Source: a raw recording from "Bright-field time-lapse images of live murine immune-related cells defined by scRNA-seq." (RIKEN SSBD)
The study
The depositors filmed single live mouse cells, then isolated each with an automated cell picker and assigned its type by single-cell RNA sequencing. One set covers three cell lines (T cell, leukemia, hematopoietic progenitor); the other covers primary blood CD4+ T, CD8+ T and B cells.

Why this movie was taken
It is one recording of many in a collection pairing label-free images with a sequencing-based cell type; it was not chosen for any event. It shows one cell typed as the T cell line, from a mixture of the three lines (mixture inferred from the file name). Greyscale transmitted light, Nikon Ti2-E, 20x objective, one focal plane; brightness is optical contrast and depends on focus, with no reporter. 30 frames, 1 min apart, 0 to 29 min. Field 32 x 32 µm, enlarged 4x to 0.08 µm per pixel, so the enlargement adds no real detail. The crop appears re-centred on the cell in each frame (inferred), so travel across the dish cannot be read. No treatment or control is recorded; medium, temperature and substrate are unknown.

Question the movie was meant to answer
No specific question is stated; what do the outline, size, surface and internal texture of this cell look like over 29 min, and do they change?

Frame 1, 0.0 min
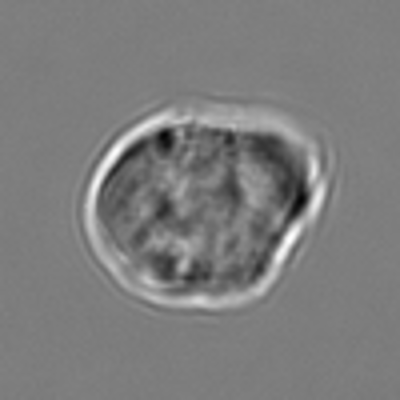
This is a single mouse T cell line cell, typed afterwards by sequencing. A T cell of this kind has a nucleus that fills much of the body, a thin rim of cytoplasm with mitochondria and vesicles, and a membrane held in tension by cortical actin and myosin. In other work, local weakening of that cortex lets blebs swell out, while localised actin assembly pushes out lamellar protrusions, so the outline partly reports cortical activity. With no label or recorded stimulus, the movie can test only whether shape, size and texture hold steady over half an hour.

The cell now looks intact and mildly asymmetric. It spans about 19 by 16 µm, far larger than a resting primary lymphocyte and in keeping with a growing cell line. One side is smoothly rounded, as expected under even cortical tension; the opposite side extends into a blunt shoulder beside a flattened, slightly indented flank. That shoulder is probably a broad protrusion or bleb, though one frame cannot show whether it is advancing or retracting. The mottled interior suggests a crowded, organelle-rich cytoplasm over and around the nucleus, but no nuclear boundary is clear. The dark spots near the edge could be vesicles, granules or membrane folds, and their contrast depends on focus.

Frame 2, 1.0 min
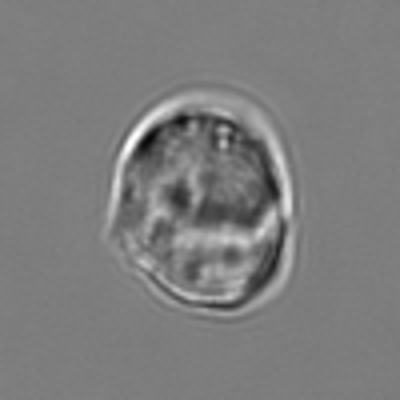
The T cell remodels its whole outline within a minute, so its cortex is probably active, although a loosely attached cell rolling over could give part of the same result. The blunt shoulder and its indented flank are gone. The body, once widest across, is now about 15 µm wide and 18 µm long, with a smooth dome at one end and a small pointed corner on the side opposite the former shoulder. Retraction of the shoulder by actomyosin contraction, with cytoplasm pushed elsewhere, would fit. The slightly smaller projected area could mean that the cell became taller, and need not mean lost volume.

Inside, a sharp boundary now crosses the cell and meets the edge at a slight notch. It may be a membrane fold, the base of a broad protrusion, or the nuclear margin brought into focus. It is not evidence of division: no chromosomes or paired furrows can be seen. The continuous outline suggests that the membrane remains intact.

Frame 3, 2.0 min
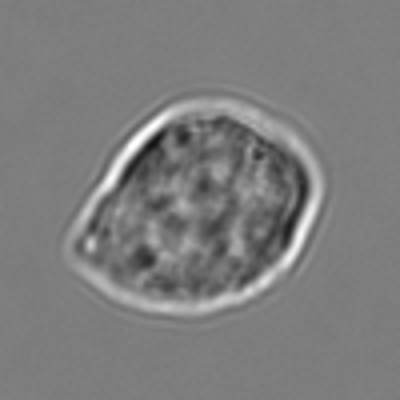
The T cell becomes polarised, drawing the small pointed corner out into a tapered end while the opposite side stays broad and round. The tip now lies roughly 3 µm farther from the cell's centre, and the body is about 21 µm long. One flank has a shallow kink where the taper begins, perhaps where the cortex is contracting. The tip could be an actin-driven protrusion or a uropod-like rear held by adhesion; with the cell re-centred in each frame, front and rear cannot be assigned. Its smooth taper looks less like a spherical bleb.

The boundary that crossed the cell has vanished, leaving an evenly mottled interior. Loss within a minute favours a transient membrane fold or protrusion base over a fixed internal partition, although a nuclear margin slipping out of focus is still possible. The larger projected area probably reflects flattening or reorientation rather than growth, which would be far slower. A small refractile granule or vesicle sits near the tip, so some cytoplasm probably extends into it.

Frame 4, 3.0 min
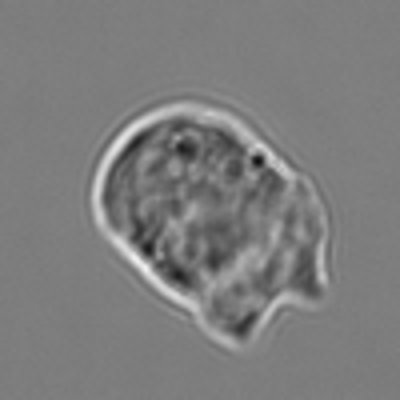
The T cell replaces its single taper with a broad, two-pointed protrusion at another part of its edge, so its cortex is being reorganised faster than any stable polarity could form. The former tip has been drawn in and that side is now a smooth dome. The new protrusion's points sit about 8 µm apart, with a concave edge between them. Spherical, pressure-driven blebs would bulge outward, so this edge looks more like an actin-supported lamella or ruffle, perhaps held at its corners by adhesion or stiff actin bundles.

Shallow notches on both flanks, joined by faint bands across the cell, mark where the thinner-looking protrusion probably meets the main body. This resembles the boundary at 1 min and strengthens its reading as a protrusion base. Three dark granules or vesicles appear to keep nearly the same arrangement, arguing against whole-cell rolling this time, although their identities are uncertain across a minute. The refractile granule from the old tip is no longer evident; it may have moved or left focus.

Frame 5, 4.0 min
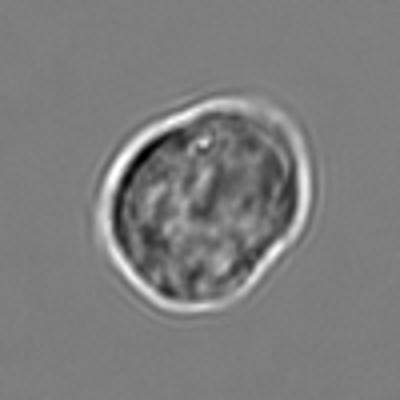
The T cell withdraws its two-pointed protrusion within a minute and shortens to an oval about 15 by 18 µm, from roughly 20 to 21 µm long. Its short axis hardly changes, so this is loss of the protrusion more than full rounding. Both corners are lost and that side is smooth, so any adhesion or actin bundles holding them were short-lived. Actin disassembly with actomyosin contraction could pull the protrusion in, though the cell may also have tipped it out of view. The heavier dark crescent along one flank may mean a taller, steeper edge, but focus could produce it too.

The cell is not fully relaxed: two shallow indentations mark off a broad, low bulge, and a faint arc runs about 1.5 µm inside its edge. This could be a bleb lifted off its old cortex, which in other cells can remain as an actin scar beneath the new membrane (PMC5532237), or a fold or nuclear margin. The earlier dark granules cannot be matched securely. One refractile granule near the edge may be one of them at a different depth, so some rotation is possible.

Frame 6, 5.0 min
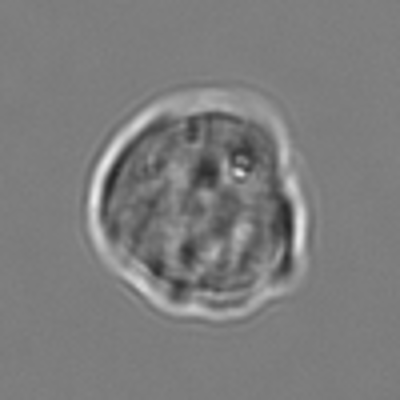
The T cell swaps its smooth oval outline for several small bulges at once, so its cortex now seems to yield or push out at separate sites. A smooth, organelle-poor cap, about 9 to 10 µm wide and up to 2 µm deep, lies outside a dark arc at one end. Its even curve and clear contents suggest a broad bleb, with cytosol lifting the membrane off the cortex, but a thin actin-rich lamella would look similar. A second bulge meets it at a sharp notch, and the opposite margin is scalloped with a line running inside it, perhaps a fold or an older cortical edge.

If it is the same one, the refractile granule has moved roughly 3 to 4 µm and now sits beside a small ring-shaped partner. Transport, cytoplasmic flow or partial rotation could do this. Rotation might also have carried the earlier bulge round to the side, but the dark crescent stays nearly in place, so turning alone does not explain the change.

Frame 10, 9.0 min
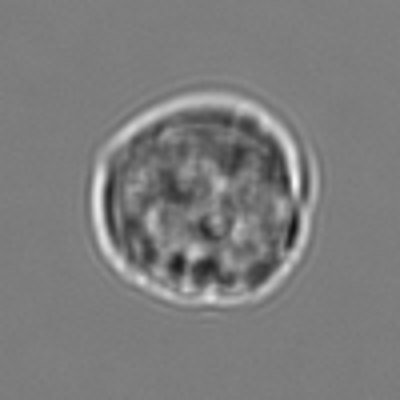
The T cell draws in its bulges and becomes rounder, but its cortex keeps producing short-lived local protrusions. By 6 min the broad clear cap has gone and a blunt corner projects beside a concave flank. A minute later that corner is reduced to a small notch, while a new blunt corner stands at another part of the edge; it too has gone by 8 min, and the body stays near 17 µm across. Actomyosin tension probably restores the round outline, although rolling could also hide protrusions. At 9 min a thin, clear crescent, about 5 µm long and 1 to 1.5 µm deep, lies outside a sharp inner edge on one flank. This could be a new shallow bleb over the old cortex, or an overlapping lamella.

A ring-like feature about 4 to 5 µm wide appears near the centre at 8 min but is not recognisable a minute later. It might be a nuclear structure or vacuole passing through focus. A refractile spot is blurred near the edge at 6 min, lies within 1 µm of the 5 min granule at 7 min, and is sharp again about 5 µm away at 8 min. Two granules coming into focus in turn would explain this as well as one granule moving back and forth. Neither is evident at 9 min. Several dark bodies now line one margin, probably vesicles or granules; the outline remains intact.

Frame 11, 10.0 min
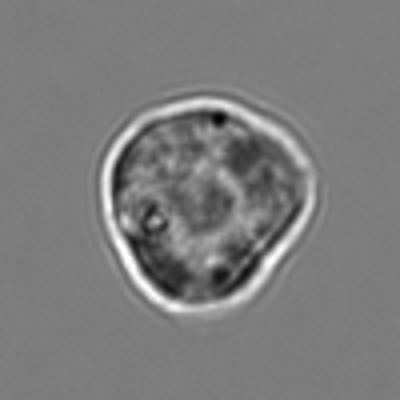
The T cell replaces its shallow crescent with a more angular outline, so its cortex is still shifting tension around the edge without net spreading; the body stays near 17 µm across. The crescent has been drawn in or turned out of view, and a blunt corner now projects near that site between two flattened flanks. Beside the corner, a nearly straight line about 9 µm long runs roughly 1 µm inside the edge, with a dark strip outside it. This could be a cortical layer beneath a low bleb or a folded lamella.

The interior is also rearranged: the row of dark bodies is broken up, and a sharp ring-shaped granule or vesicle, about 2 µm wide, sits near one flank. It may be the fainter ring that was nearer the centre at 9 min, implying partial rotation or cytoplasmic movement. A rounded central zone, 4 to 5 µm wide, resembles the ring at 8 min. Its return favours a persistent structure moving through focus, perhaps nuclear, though its identity remains open.

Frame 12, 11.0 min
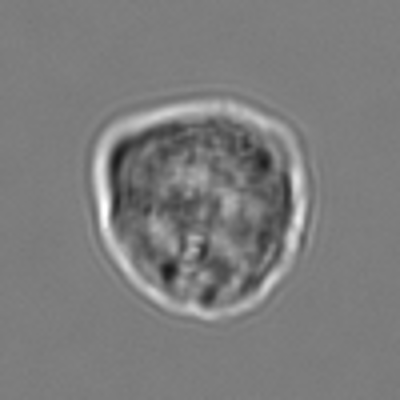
The T cell shifts its protruding site again without net spreading, keeping a body about 17 µm across. The blunt corner has rounded off, while a broad shoulder now stands out on the opposite side, with a dark wedge beneath its edge. Contraction at one site and cortical yielding or actin-driven extension at another would fit, although tilting could contribute. The straight line near the old corner is now a short remnant about 2 µm long, without its strong dark strip, which favours a transient fold or the base of a low protrusion over a fixed structure. A small notch elsewhere may be a new local fold.

The refractile ring, if it is the same vesicle or granule, has moved about 4 µm inward and looks less regular. Likely matches for the dark bodies do not share one turning direction, so simple in-plane rotation fits poorly; rolling in depth or independent cytoplasmic movement remains possible. The rounded central zone has lost its boundary, so its nuclear identity remains unproven.

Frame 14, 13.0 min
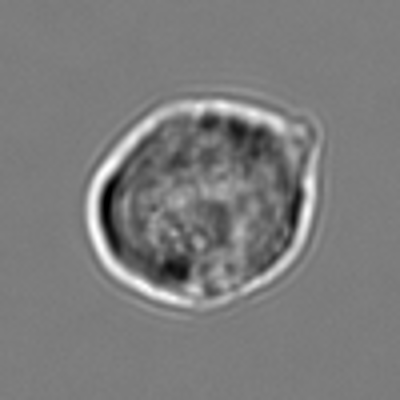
The T cell first smooths its outline, then pushes out a small new protrusion, repeating the cycle of local protrusion and recovery. By 12 min the broad shoulder has rounded away, probably under cortical tension, but a dark, folded band about 1 µm inside one flank suggests a membrane fold or low bleb there. A minute later that band has largely gone, and a thin, pale knob about 2 µm wide projects from a neighbouring part of the edge. The main body's margin still curves beneath it, enclosing a clear wedge. This could be a small bleb or an actin-supported ruffle seen edge-on.

Inside, a dark zone about 3 µm wide appears near the centre at 12 min and stays there at 13 min, perhaps a nucleolus, although focus could produce it. Nearby refractile granules, if the same ones, shift about 4 µm toward a flank and then back inward. That contrast favours independent cytoplasmic movement over simple in-plane rotation.

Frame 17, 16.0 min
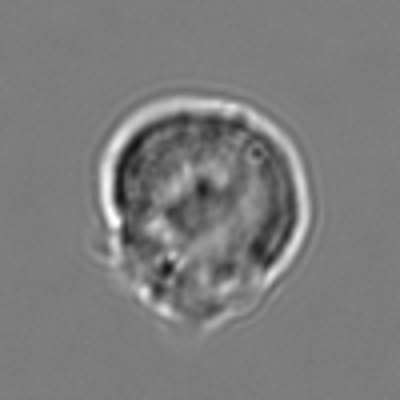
The T cell first draws in one small protrusion after another, then reorganises a whole end of its body, so the cortical cycle continues and now involves a larger region. By 14 min the knob is gone and a clear, rounded bulge about 3 µm wide stands beside a sharp notch elsewhere, probably a small bleb. It too disappears within a minute, leaving a mostly smooth oval with a tiny spike on one flank and, near it, a strongly dark body about 2 µm wide under a brightened, notched stretch of edge, perhaps a granule beside a local infolding.

At 16 min the cell has a round dome at one end and a ragged, tapering region about 12 µm wide at the other, with a fine projection at its side. Its weak, uneven rim suggests a thin, actin-driven lamella or ruffle, although clustered blebs or tilt could contribute. The rim is too faint at the tip to trace, but the cell keeps its size and internal contrast, so rupture is not indicated. Granules lie near the protrusion's base, perhaps carried by cytoplasmic flow. The central dark zone is broad and clear at 14 min, about 4 to 5 µm across with darker spots inside, faint at 15 min and visible again, more irregular, at 16 min. That pattern fits a persistent body moving through focus, perhaps a nucleolus, but does not identify it.

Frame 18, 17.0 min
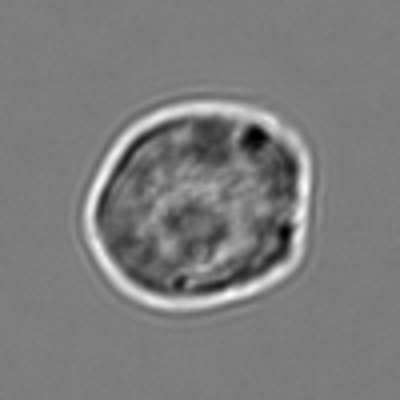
The T cell pulls in its ragged, tapering end within a minute and restores a continuous, smooth edge there, so even this large protrusion was short-lived. Actin disassembly with actomyosin contraction would fit. The closed rim also supports an intact membrane at 16 min, when the tip was too faint to trace. The body is now about 18 by 17 µm, longest across its former short axis.

The cortex is still uneven: a neighbouring side is flattened between a small notch and a blunt corner, and a line runs 1 to 2 µm inside the edge near that corner, perhaps a fold left by the retraction. A dark body about 2 µm wide lies by the notch, close to where a small ringed granule sat. If they are the same granule at different depths, and a second granule near the old protrusion is also a match, both moved under 2 µm, favouring retraction over whole-cell turning. A rounded central zone about 5 µm wide is again visible, possibly nuclear.

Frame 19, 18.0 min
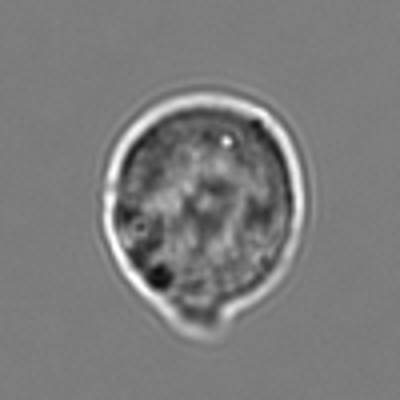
The T cell rounds most of its edge and pushes out one small, lopsided protrusion, so the cortex again yields or extends at a single site within a minute. The notch and blunt corner are gone, leaving a body about 16 by 17 µm. The new process is 4 to 5 µm wide at its base and about 2 µm long, merging smoothly into one flank and ending at a sharp notch on the other. Its off-centre, pointed form and faint rim suggest a thin actin-driven ruffle or hook, though a bleb leaning to one side remains possible.

Whole-cell turning is not needed to explain the change. Dark bodies lie near two opposite parts of the edge at both 17 and 18 min, each within about 2 µm of its likely match, with the one beside the protrusion now larger and darker and the other smaller. Changes in depth would do this, so a large turn in the plane is unlikely. A ringed vesicle or granule lies nearby, and a bright refractile spot appears across the cell. The central zone has lost its clear border, so its nuclear reading gains no support.

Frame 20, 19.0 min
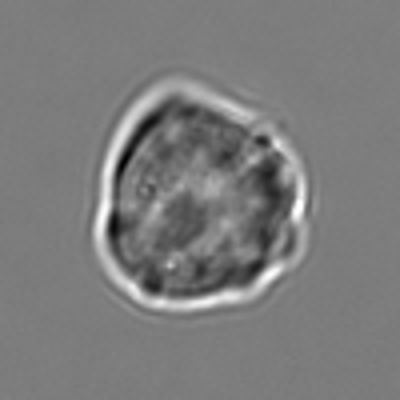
The T cell takes in its hooked protrusion and spreads the deformation over several sites, so cortical control again shifts within a minute. The hook's end is now a broad, smooth margin, while a blunt corner rises at the opposite end and a small clear bulge, about 4 µm long and 1 to 2 µm deep, sits outside a dark inner edge on one flank. That bulge is probably a low bleb over older cortex, though a folded lamella is possible. The dark crescent beside the corner could be a steep edge or fold.

A dark body near the edge stays within about 2 µm of a likely match, now beside a new notch, and the ringed granule shifts about 3 µm, so a large turn in the plane looks unlikely this time. The bright refractile spot would need to travel about 11 µm, so a different granule entering focus is more plausible. A dark central zone, about 3 by 4 µm, is visible again, perhaps nucleolar, but its inconsistency keeps that a guess.

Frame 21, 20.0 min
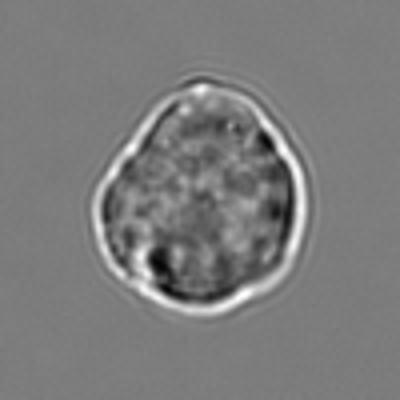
The T cell turns its blunt corner into a broad dome and takes in the small clear bulge, so cortical yielding and recovery again occur together at separate sites. The dome is about 11 µm wide at its base and bounded by a shallow indentation on each flank. Its even curve fits cytoplasm filling a weakly restrained region between contracted cortical zones, but a thick actin-supported lobe is possible. The body remains about 17 by 19 µm, so this is redistribution without clear net spreading.

Near the opposite end, a bright streak about 3 µm long now borders a strongly dark body, close to where a smaller dark body lay. This pairing looks like a surface fold or cleft seen partly from the side, though a vesicle changing focus could contribute. The dark spot beside one indentation barely moves, arguing against a large in-plane turn. The central dark zone loses its clear outline again, and the ringed granule has no secure match.

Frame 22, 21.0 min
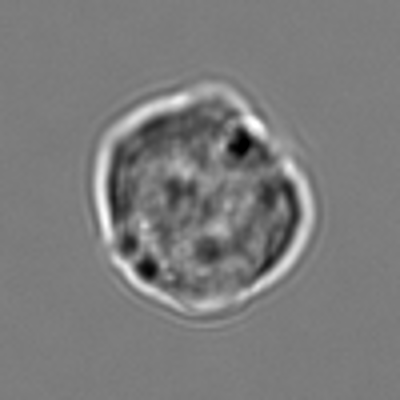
The T cell loses the symmetric neck around its dome: one flank fills out into a broad shoulder while the opposite indentation sharpens into a notch, leaving a blunt corner. Cytoplasm probably moved into the slackened flank as the cortex contracted or folded inward at the notch. The body stays about 17 by 18 µm, so this is again redistribution. The rim is faint for roughly 2 µm at the notch, more likely a fold out of focus than a rupture, since the interior keeps its contrast.

A strongly dark body, about 2 µm wide, sits inside this notch, near the smaller spot at 20 min. At the opposite end the bright streak has gone, but a compact round dark body remains within about 1 µm of its former partner. Its persistence favours a vesicle or granule over the cleft suggested earlier. These near-matches argue against a large in-plane turn. Dark patches within the central region might be nucleoli, but their new positions and focus dependence leave that a guess.

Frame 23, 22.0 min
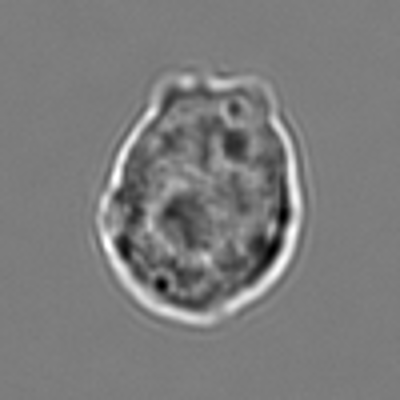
The T cell opens out its notch and pushes a broad, flat-ended protrusion from the same end, so a site that was drawn in a minute ago now extends. The process is about 9 µm wide and 2 to 3 µm long, with flared corners, shallow necks on both flanks and a tiny dip in its front. It resembles the two-pointed protrusion at 3 min, and its flat front and faint rim again suggest an actin-supported lamella or ruffle, though two adjoining blebs could look similar. The body is now about 16 by 19 to 20 µm, narrower as well as longer, consistent with cytoplasm moving into the protrusion.

The dark body by the old notch stays within 1 µm after the notch disappears, so it is probably a granule or vesicle rather than part of that fold. A ringed granule now lies beyond it, inside the protrusion's base. The opposite dark body shifts under 2 µm, again arguing against a large in-plane turn. A low clear bulge on one flank may be a small bleb. The dark central zone, about 4 µm across, could be nuclear, but remains unidentified.

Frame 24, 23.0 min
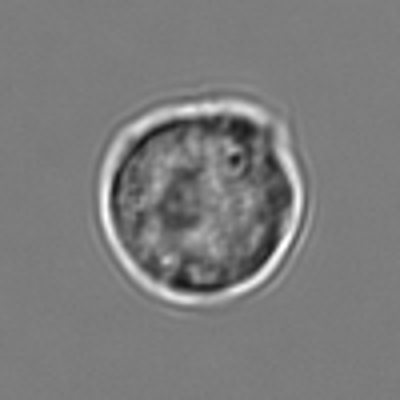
The T cell withdraws its flat-ended protrusion within a minute and rounds up to about 16 by 16 µm, so this extension was as short-lived as the similar one at 3 to 4 min. Both flared corners and the necks are gone, and the low bulge on the flank has smoothed out too. Actin disassembly with actomyosin contraction probably drew the protrusion in. The smaller projected area suggests a taller cell rather than lost volume. A small notch with a faint outer lip, near one former corner, may be membrane left folded by the retraction.

A ringed granule now lies near that notch. It could be the one from the protrusion's base, carried about 4 µm inward, or the neighbouring dark body at a different depth. Near the opposite edge, a bright spot lies within 2 µm of the former dark body, perhaps the same granule with its contrast reversed by focus. The central dark zone stays within about 2 µm but is paler inside, so it has persisted without being identifiable as nuclear. Together these likely matches argue against a large in-plane turn.

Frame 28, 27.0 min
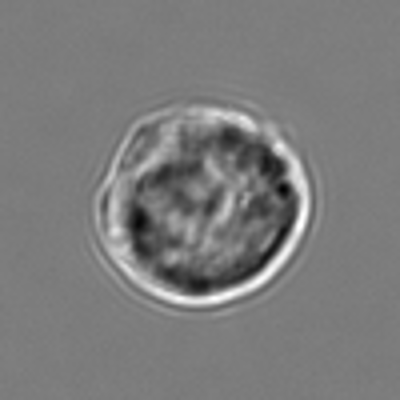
The T cell goes through another round of rounding up and local protrusion, ending with two clear bulges side by side, so its cortical activity has not settled by 27 min. It flattens along one side at 24 min and is nearly round a minute later, except for a low, faint-rimmed bulge about 4 to 5 µm wide beside a dark granule, perhaps a small bleb or ruffle. At 26 min that bulge has gone and the cell draws out a corner beside a flattened flank elsewhere. By 27 min that flank has filled out, and organelle-poor pockets stand at and beside the former corner: one about 6 to 7 µm long and 2 µm deep, the other smaller, meeting at a slight notch. A continuous inner edge runs beneath both, so cytosol has probably lifted membrane off the older cortex as adjoining blebs. Fine lines in the larger pocket leave a folded lamella possible.

The dark granule, if the same one throughout, shifts 1 to 2 µm per minute along the opposite flank, which fits slow turning or cytoplasmic flow better than tumbling. The body stays near 17 µm across. Changing central patches and streaks still do not identify a nucleus.

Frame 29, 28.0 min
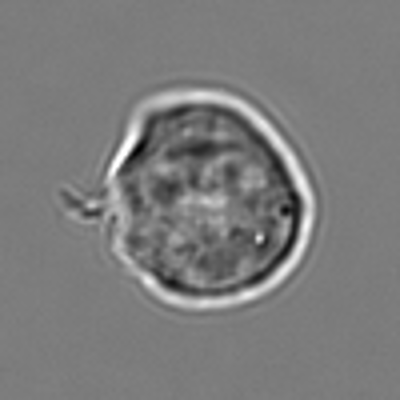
The T cell draws in its larger clear pocket and extends a thin, bent process from beside the smaller one, the longest thin protrusion so far. It is about 4 µm long and roughly 1 µm thick, too slender and kinked for a pressure-filled bleb. An actin-supported ruffle or lamella seen edge-on would fit, as would a membrane tether left by retraction. This strengthens the folded-lamella alternative at 27 min, at least for the smaller pocket, though debris stuck to the surface cannot be excluded.

The flank where the larger pocket stood is now flattened to slightly concave over a dark inner strip, probably from cortical contraction or a fold left by retraction. The body stays about 17 by 18 µm and the rest of its rim is smooth, so the remodelling is again local. The dark granule moves about 1.5 µm farther along the opposite flank, consistent with the slow turning or flow noted earlier. A bright refractile granule appears nearby, without a secure match.

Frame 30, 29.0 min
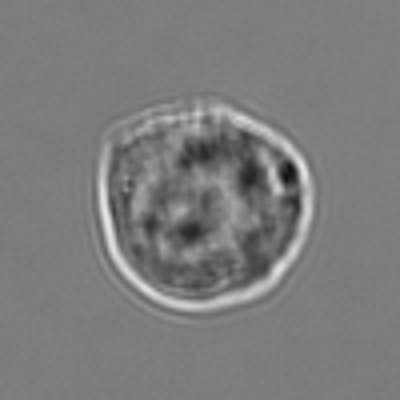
The T cell takes in its slender process within a minute and raises a new clear pocket on a neighbouring part of its edge, so cortical remodelling continues to the last frame. The process's site is now a smooth, continuous margin, which fits retraction of an actin-supported fold or tether, though the process could have detached or turned out of view. The new pocket, about 7 µm long and 1 to 1.5 µm deep, lies outside an irregular inner edge, probably as a low bleb over older cortex. Short streaks across the rim at one end leave a folded lamella possible.

A larger dark body beside a bright streak now lies about 3.5 µm from the dark granule's last position, back against its earlier drift along the flank. Either the slow movement has reversed or this is a different body beside a fold; the match is uncertain. Dark central patches still do not identify a nucleus.

The body remains about 17 by 16 µm, and its projected area since 23 min has averaged about 6% below the earlier mean, a modest change that flattening or rounding could give without loss of volume. Over 29 min, the cell shows repeated local protrusion and recovery, without sustained spreading, lasting polarity, or visible division or rupture.

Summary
This T cell line cell repeatedly deforms and restores its edge while nearly keeping its overall size. A contractile actomyosin cortex probably holds the body round, while local weakening lets blebs swell out and local actin assembly drives lamellae or ruffles; none of these molecules is labelled here. The cell starts with a blunt shoulder (0 min), tapers to about 21 µm (2 min), extends a two-pointed protrusion (3 min) and withdraws it to a smooth oval about 15 by 18 µm (4 min). Clear bulges at 5 min suggest blebs over older cortex. Smaller protrusions come and go until a ragged end about 12 µm wide forms at 16 min and is drawn in by 17 min. A dome at 20 min, a flat-ended protrusion at 22 min, paired clear pockets at 27 min and a slender process at 28 min follow, each largely gone or reshaped within about a minute. A new low pocket stands at 29 min, so the activity has not settled. No division, rupture or lasting polarity is seen.

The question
The movie answers the question partly. Outline and surface are answered clearly: the cell is rounded but changes shape almost every minute, with smooth domes, notches, clear pockets and thin processes (compare 3 with 4 min, 16 with 17 min, 22 with 23 min). The body is mostly 15 to 19 µm across, 20 to 21 µm at its longest (2 to 3 min), and about 17 by 16 µm at 29 min. Projected area falls about 14% as the flat-ended protrusion is withdrawn (22 to 23 min) and then averages about 6% below its earlier mean. That is small: it was as low at 1 and 4 min, and two other cells of this line shifted by about 4% down and 7% up over the same interval. Volume cannot be read from one plane. Texture stays mottled and granular, but its pattern changes with focus and possible turning. A rounded dark zone 4 to 5 µm wide recurs near the centre (8, 10, 14, 22 min) and could be a nucleolus, but the nucleus and organelles remain unidentified. One-minute spacing hides how each protrusion grows, and travel cannot be read.

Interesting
1. Protrusions of different form share one edge: smooth, organelle-poor pockets (5, 27 min) and flat or angular ones (3, 22 min). The cell may use both blebs and actin-driven lamellae. Moderately sure that the forms differ, less sure of the mechanism: in primary mouse cytotoxic T cells, blebs about 3 µm wide appeared only when Arp3 was depleted, growing in about 19 s and retracting in about 32 s (PMC7028084). The broadest pockets here are two to three times wider, and single blebs could come and go between frames. Film F-actin and membrane reporters every few seconds, with and without Arp2/3 or myosin II inhibitors.

2. Protrusion sites keep shifting without lasting polarity. Two other recordings of this line also reshape without a lasting front or tail, whereas one leukemia cell keeps a long tail, so this may be typical of the line. It could be spontaneous cortical activity in a weakly attached cell, or a response to handling or light. The shifting is clear in the images, but rolling may add to it and the cause is a guess. Image in three dimensions on adhesive and non-adhesive surfaces, varying light dose and checking viability.

3. Dark bodies recur near two opposite parts of the edge in most frames from 13 to 23 min, often within 1 to 2 µm between frames, while the outline reshapes. This argues against large, lasting turns in the plane over that period. They could be vesicles, lipid droplets or lysosomes held in cortical cytoplasm. Identity and matching are uncertain. Use lipid and lysosome dyes with fast z-stacks.

